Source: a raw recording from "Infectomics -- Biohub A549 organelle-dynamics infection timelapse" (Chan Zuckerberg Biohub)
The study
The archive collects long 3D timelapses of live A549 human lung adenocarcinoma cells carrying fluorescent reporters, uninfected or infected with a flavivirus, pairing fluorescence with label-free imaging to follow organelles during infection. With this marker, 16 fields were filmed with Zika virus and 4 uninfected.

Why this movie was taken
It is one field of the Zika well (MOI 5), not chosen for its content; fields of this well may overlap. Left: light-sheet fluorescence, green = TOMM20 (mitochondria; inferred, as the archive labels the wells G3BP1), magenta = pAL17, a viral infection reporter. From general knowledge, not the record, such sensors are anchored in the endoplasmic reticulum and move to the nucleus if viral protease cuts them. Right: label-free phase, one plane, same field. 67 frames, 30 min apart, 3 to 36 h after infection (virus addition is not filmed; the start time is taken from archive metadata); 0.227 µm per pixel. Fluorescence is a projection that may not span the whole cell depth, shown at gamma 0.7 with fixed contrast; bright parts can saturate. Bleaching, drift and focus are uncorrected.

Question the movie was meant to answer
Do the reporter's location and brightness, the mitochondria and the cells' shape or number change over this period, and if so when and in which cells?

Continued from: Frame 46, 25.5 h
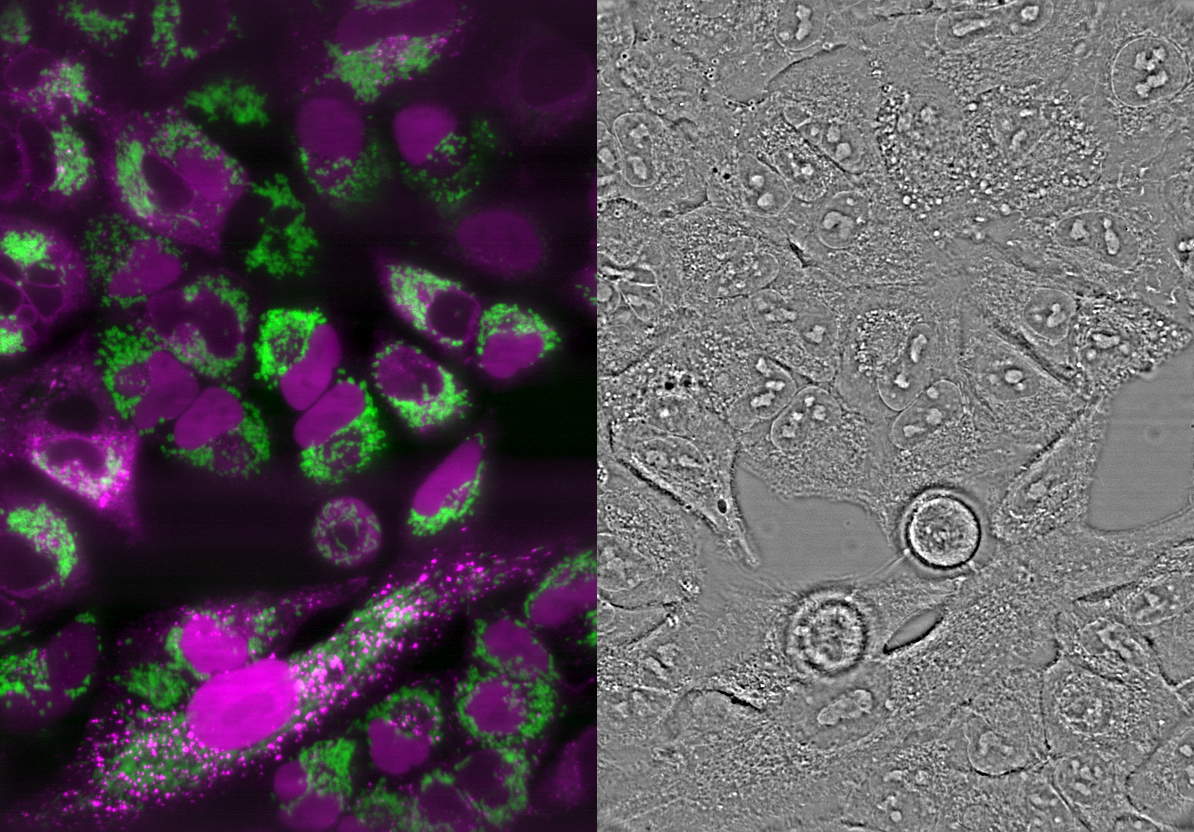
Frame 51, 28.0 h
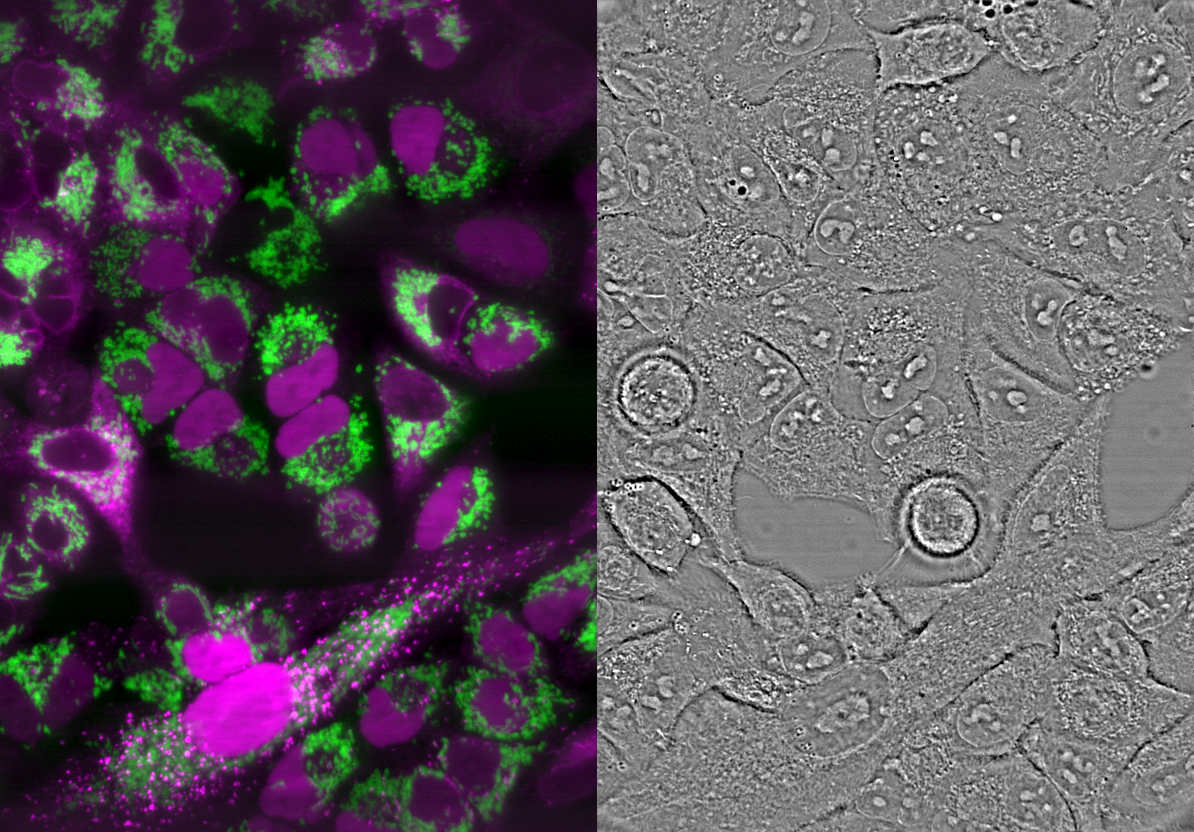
Probable pAL17 cleavage and mitosis continue side by side. The round cell near the large spread cell divides by 27.0 h, and its daughters spread by 28.0 h, at least one with mitochondria around a dim nucleus. The compact bright nucleus stays in place, so it belongs to a separate cell and the dimmer neighbour was the one in mitosis. That bright nucleus now approaches saturation like the large cell's, consistent with accumulating cleaved reporter. The bright cell on the left still has a dark nucleus within ER-like signal, so high expression alone does not fill nuclei.

A top cell rounds by 27.0 h and is a pair by 27.5 h. A left-edge cell also rounds and re-spreads, probably dividing, while one above it rounds by 27.0 h and stays round. The long-rounded cell remains undivided after about 8.5 h, with threadlike mitochondria, arguing against advanced apoptosis.

In the two granular cells, mitochondria look fuller again and granularity eases, weakening my cytopathic reading and favouring focus or a reversible change.

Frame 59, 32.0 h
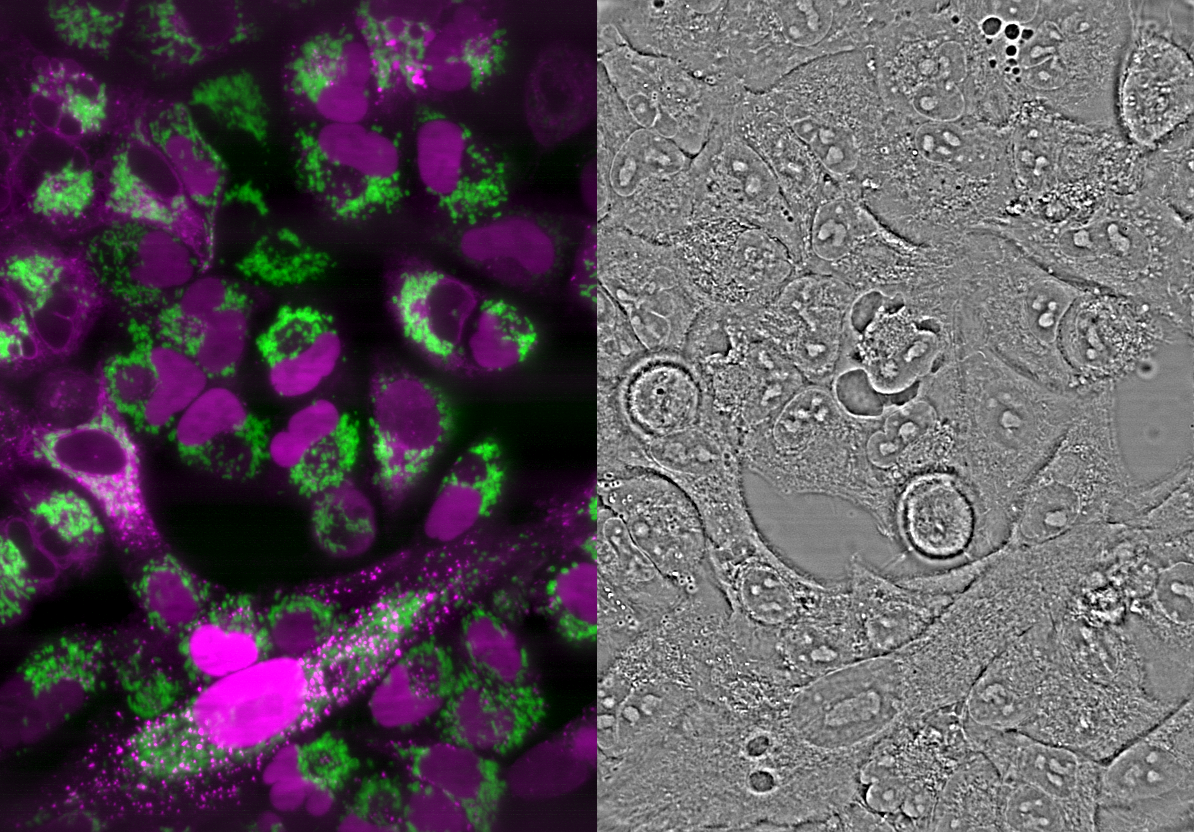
The first convincing cell damage now appears among cells with filled nuclei. In the upper cell of the close central pair, smooth compartments open at its margins from about 30.0–30.5 h and are large by 32.0 h, as its mitochondria draw into a tighter ring. Its neighbour's nucleus becomes lobed by 32.0 h, as does one in a retracting bottom cell. In other work, Zika causes cytoplasmic vacuoles typical of paraptosis in neural progenitors [PMC9555206]; here, these spaces could also be blebs or gaps left by contraction, and death is not established.

In the long-rounded cell, mitochondria gather to one side by 31.5–32.0 h, leaving pAL17-bearing cytoplasm on the other, and the central bar seen soon after rounding is gone. It is still round and undivided about 12.5 h after rounding, so this polarisation could precede either a late division or an exit without one. The left rounded cell has also stayed round for about 5 h; it had a dark nucleus when it rounded, so its delay has no visible reporter response to go with it. The bright cell beside it still excludes pAL17 from its nucleus.

A bubbly mass containing some TOMM20 arrives abruptly at 28.5 h on the lower right, probably a dead cell landing on the sheet, and shrinks. Another top cell gains coarse pAL17 clumps, possibly aggregates.

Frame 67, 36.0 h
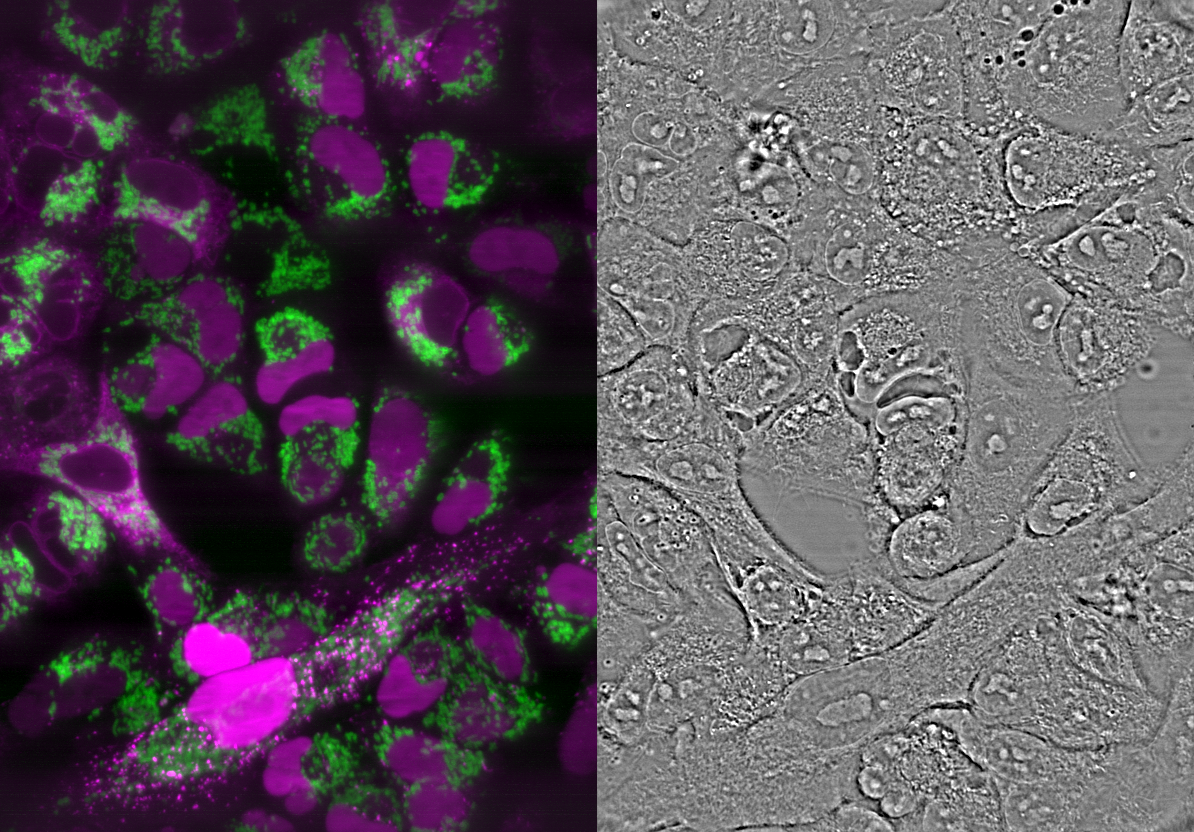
One cell probably dies here, and damage spreads among cells with filled nuclei. In the upper left, a cell with a filled nucleus loses its nuclear pAL17 and mitochondrial network between 32.5 and 33.5 h, as a bubbly mass appears in its place. That speed fits apoptosis or lysis, with viral cause unproven.

In the upper cell of the close central pair, mitochondria encircle a clearer zone that presses the nucleus into a crescent by 36.0 h. In other work in A549 cells, Zika replication vesicles cluster on one side of the nucleus inside a vimentin cage by about 30 h [PMC13288479]; that is probable here, but unlabelled. The lower cell's nucleus also becomes a crescent, but a newborn neighbour lies across its mitochondrial zone, with its own rim and mitochondria visible there at 36.0 h, so outside pressure could bend it. The upper cell's marginal spaces reshape and divide rather than simply grow, and new ones open beside the left cell of the central cluster from about 33 h, favouring gaps left by contraction over progressive vacuolation.

The long-rounded cell blebs and splits at 33.0 h, about 13.5 h after rounding, and two smaller bodies are clear by 33.5 h. The left rounded cell also becomes two at 33.0 h, after about 6 h; its daughters flatten by 35–36 h, while those beside the gap stay compact. Mitosis was therefore delayed rather than blocked. A top-right cell rounds by 32.5 h and is a pair by 33.5 h, so quick division persists. The large cell's nucleus stays near saturation, while the bright left cell still excludes pAL17, so the response remains cell-specific to the end.

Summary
In these A549 cells, pAL17 probably starts on the ER and reaches the nucleus when Zika protease cuts it, so nuclear filling should mark viral protein production. At 3–12.5 h most cells keep reporter at nuclear rims and in cytoplasm, and mitochondria are mostly tubular. The large spread cell's nucleus roughly doubles in brightness between 12.5 and 16 h without a cytoplasmic rise, is clearly filled by 19 h and nears saturation by 28 h. The central cells and many others follow more dimly, while the bright cell on the left keeps a dark nucleus at 36 h. Division continues throughout, and cells close most of the upper gap by 28 h, although one cell stays round for about 13.5 h before dividing. From about 19–24 h, several cells with filled nuclei gather increasingly granular mitochondria around a clear zone beside the nucleus, and by 36 h this zone presses at least one nucleus into a crescent. One cell with a filled nucleus probably dies at 32.5–33.5 h.

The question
The movie answers this partly. pAL17 location and brightness change clearly: comparing 12.5, 19, 28 and 36 h shows gradual nuclear gain in the large cell, its compact neighbour, the central cluster and the upper cells, but not in the bright left cell. In three uninfected fields filmed alongside, nuclei stay dim within ER-like reporter to 36 h, whereas two other fields of the infected well also gain filled nuclei, so the gain goes with infection rather than with time in culture. Similar ER-anchored reporters enter the nucleus in dengue-infected cells from about 8 h and not in mock cells [PMC9640912]. Mitochondria reorganise from about 19–24 h, mainly in cells with filled nuclei. Cell number rises by division, with one probable death; shape changes are mostly mitotic until about 30 h, when nuclear deformation and marginal spaces appear. Without a viral stain, cleavage and infection of each cell are not proven, and all infected fields come from one well. Expression, focus and projection depth also affect brightness.

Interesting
1. Several cells with filled nuclei build a round, mitochondria-poor zone beside the nucleus from about 19–24 h, and one nucleus is clearly bent by it at 36 h; a second bent nucleus is confounded by a neighbour lying over it. In A549 cells, Zika replication vesicles cluster on one side of the nucleus in a vimentin cage [PMC13288479]. This may be that compartment; I am moderately confident. Staining for dsRNA, NS3, ER and vimentin, or correlative electron microscopy, would test it, and a protease or polymerase inhibitor should prevent it if it depends on viral replication.

2. One cell stays round from about 19.5 to 33 h, at first with a metaphase-like bar, before it splits, and a left-edge cell for about 6 h. Five divisions checked in uninfected fields took 3 h or less. Zika causes mitotic abnormalities in neural progenitors [PMC5180086], but neither delayed cell showed a clear rise in nuclear pAL17 before rounding and other divisions here are quick, so confidence in a viral cause is low. Labelled chromosomes, with round-up times scored in infected and uninfected fields, would test it.

3. The bright left cell holds reporter outside its nucleus to the end, while near neighbours fill. Its nuclear region was bright at first, probably from overlying ER, and darkened by about 20 h; its cytoplasmic signal also roughly halves. It may be uninfected, restrict the virus or respond late. I am confident of the difference, not the cause. Staining this field for viral RNA, NS3 and interferon-induced proteins would separate these possibilities, and a cleavage-resistant reporter would test whether filling requires protease.

